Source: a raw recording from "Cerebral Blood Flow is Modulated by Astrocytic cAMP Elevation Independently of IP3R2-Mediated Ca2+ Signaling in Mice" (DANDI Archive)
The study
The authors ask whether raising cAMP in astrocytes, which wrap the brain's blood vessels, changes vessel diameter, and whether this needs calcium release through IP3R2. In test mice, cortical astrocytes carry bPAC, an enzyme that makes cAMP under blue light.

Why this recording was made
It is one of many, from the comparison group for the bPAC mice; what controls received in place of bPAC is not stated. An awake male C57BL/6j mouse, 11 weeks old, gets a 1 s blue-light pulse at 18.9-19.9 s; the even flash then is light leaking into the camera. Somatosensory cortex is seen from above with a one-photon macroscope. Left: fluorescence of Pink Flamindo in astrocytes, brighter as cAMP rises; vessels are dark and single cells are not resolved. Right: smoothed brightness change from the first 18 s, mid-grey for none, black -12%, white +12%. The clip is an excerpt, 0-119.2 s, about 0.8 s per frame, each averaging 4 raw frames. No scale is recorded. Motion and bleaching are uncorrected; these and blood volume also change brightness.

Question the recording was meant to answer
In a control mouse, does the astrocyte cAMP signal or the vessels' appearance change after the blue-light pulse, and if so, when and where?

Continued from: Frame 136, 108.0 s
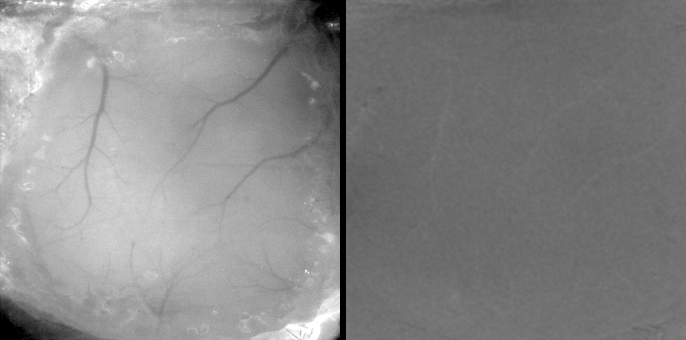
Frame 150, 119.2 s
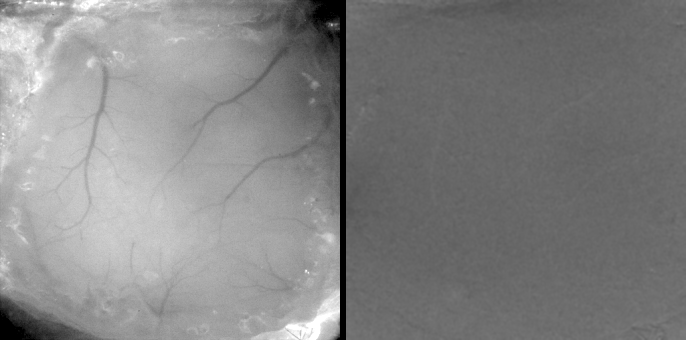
The cortex ends with three brief rounds of trunk brightening, about 4-5 s apart, each returning to the dimmer resting level. All three trunks and the left trunk's side branches brighten at 108.8 s, fade by 110.4 s, brighten again more weakly at 113.6 s, and once more at 117.6 s, when the left trunk is as bright as at 108.8 s. By 119.2 s only faint lines remain. The trunks lose about a tenth of their contrast in the first and last of these rounds without widening, so less absorbing or better-oxygenated blood fits better than defocus. No trunk visibly changes calibre.

The tissue rises and falls with the rounds, between about 1.3 and 2.3% below baseline, and the non-brain margin does the same, so these small swings probably reflect illumination or movement more than astrocyte cAMP. The level at 119.2 s lies at the bottom of this range.

Across 99 s after the pulse, this control cortex shows leaked light, a brief light effect probably on the sensor, and recurring trunk fluctuations. It shows no sustained cAMP rise or dilation, though bleaching, motion and a single trial could hide small ones.

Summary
Astrocytes here report cAMP as pooled Pink Flamindo fluorescence, while blood in the surface vessels absorbs light and stays dark. In other work, noradrenaline raises astrocyte cAMP over about 30 s [PMC6981284], and smooth muscle sets arteriole calibre.

From 0 to 18.4 s the cortex rested, with faint trunk fluctuations and no sustained event. At 19.2 s leaked blue light swamped the signal. A light-shaped trace of about 6% remained at 20.0 s, had nearly gone by 20.8 s and had vanished by 22.4 s.

The large trunks then brightened relative to tissue in recurring rounds, peaking near 32, 37, 45, 52-54, 89, 97, 109, 114 and 118 s, each fading within seconds. The trunks lost up to about 13% of their contrast without widening, which favours changes in blood content or oxygenation over defocus; movement accompanied several rounds. Tissue brightness sank to about 2% below baseline, but the non-brain margin sank equally, so bleaching, illumination or movement explains it better than cAMP. No trunk visibly changed calibre.

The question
No sustained astrocyte cAMP rise and no visible change in vessel calibre follow the pulse. The brightening at 19.2 s is leaked light. By contrast, in a bPAC mouse given the same pulse the tissue stood about 19% above baseline at 20.8 s and was still raised a minute later.

Vessel appearance does change: from 28.8 s the left and right-hand trunks brighten, most at 32.0 s, the strongest round of the recording, and recover by 34.4 s. Similar rounds recur, so in this trial alone it could be spontaneous. However, vessel contrast also dipped 8-13 s after the pulse began in three other awake controls, and not in this mouse under anaesthesia. A delayed, arousal-like response to the light is therefore possible, though the window was chosen after seeing the data and only four awake control recordings were compared.

The movie answers partly: a large, lasting cAMP response is absent, but bleaching, motion, masking during the pulse, unresolved small diameter changes and a single trial could hide small ones.

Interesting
1. The trunk round at 29-33 s may be a delayed reaction of the awake animal to the flash: four awake controls dip together, with low to moderate confidence. Other rounds are 4-9 s apart in bursts, within the 0.05-0.25 Hz range of vasomotion in awake mouse cortex [PMC12361817]. Test: many trials with sham light and masked eyes, two-wavelength haemoglobin reflectance, diameter, movement and pupil.

2. Besides leakage, tissue kept 1-2% extra brightness at 20.0 s that non-brain margins lacked, decaying within about 2 s. The same mouse under anaesthesia, given 3 s of light, shows about 3% after the light is off, again strongest in tissue and decaying within about 2 s. R-GECO1, a related mApple-based sensor, does this with a half-life under a second [PMC3586699], so blue light probably activates Pink Flamindo briefly. Moderate to high confidence. Test: cAMP-insensitive mutant, no-sensor cortex, several powers, faster frames.

3. The small tissue steps and the dimming between 64 and 72 s appear almost equally on the non-brain margin. They probably reflect illumination, movement or bleaching rather than astrocytes. Moderate confidence. Test: record an inert reference fluorophore and lamp power, and register the frames.

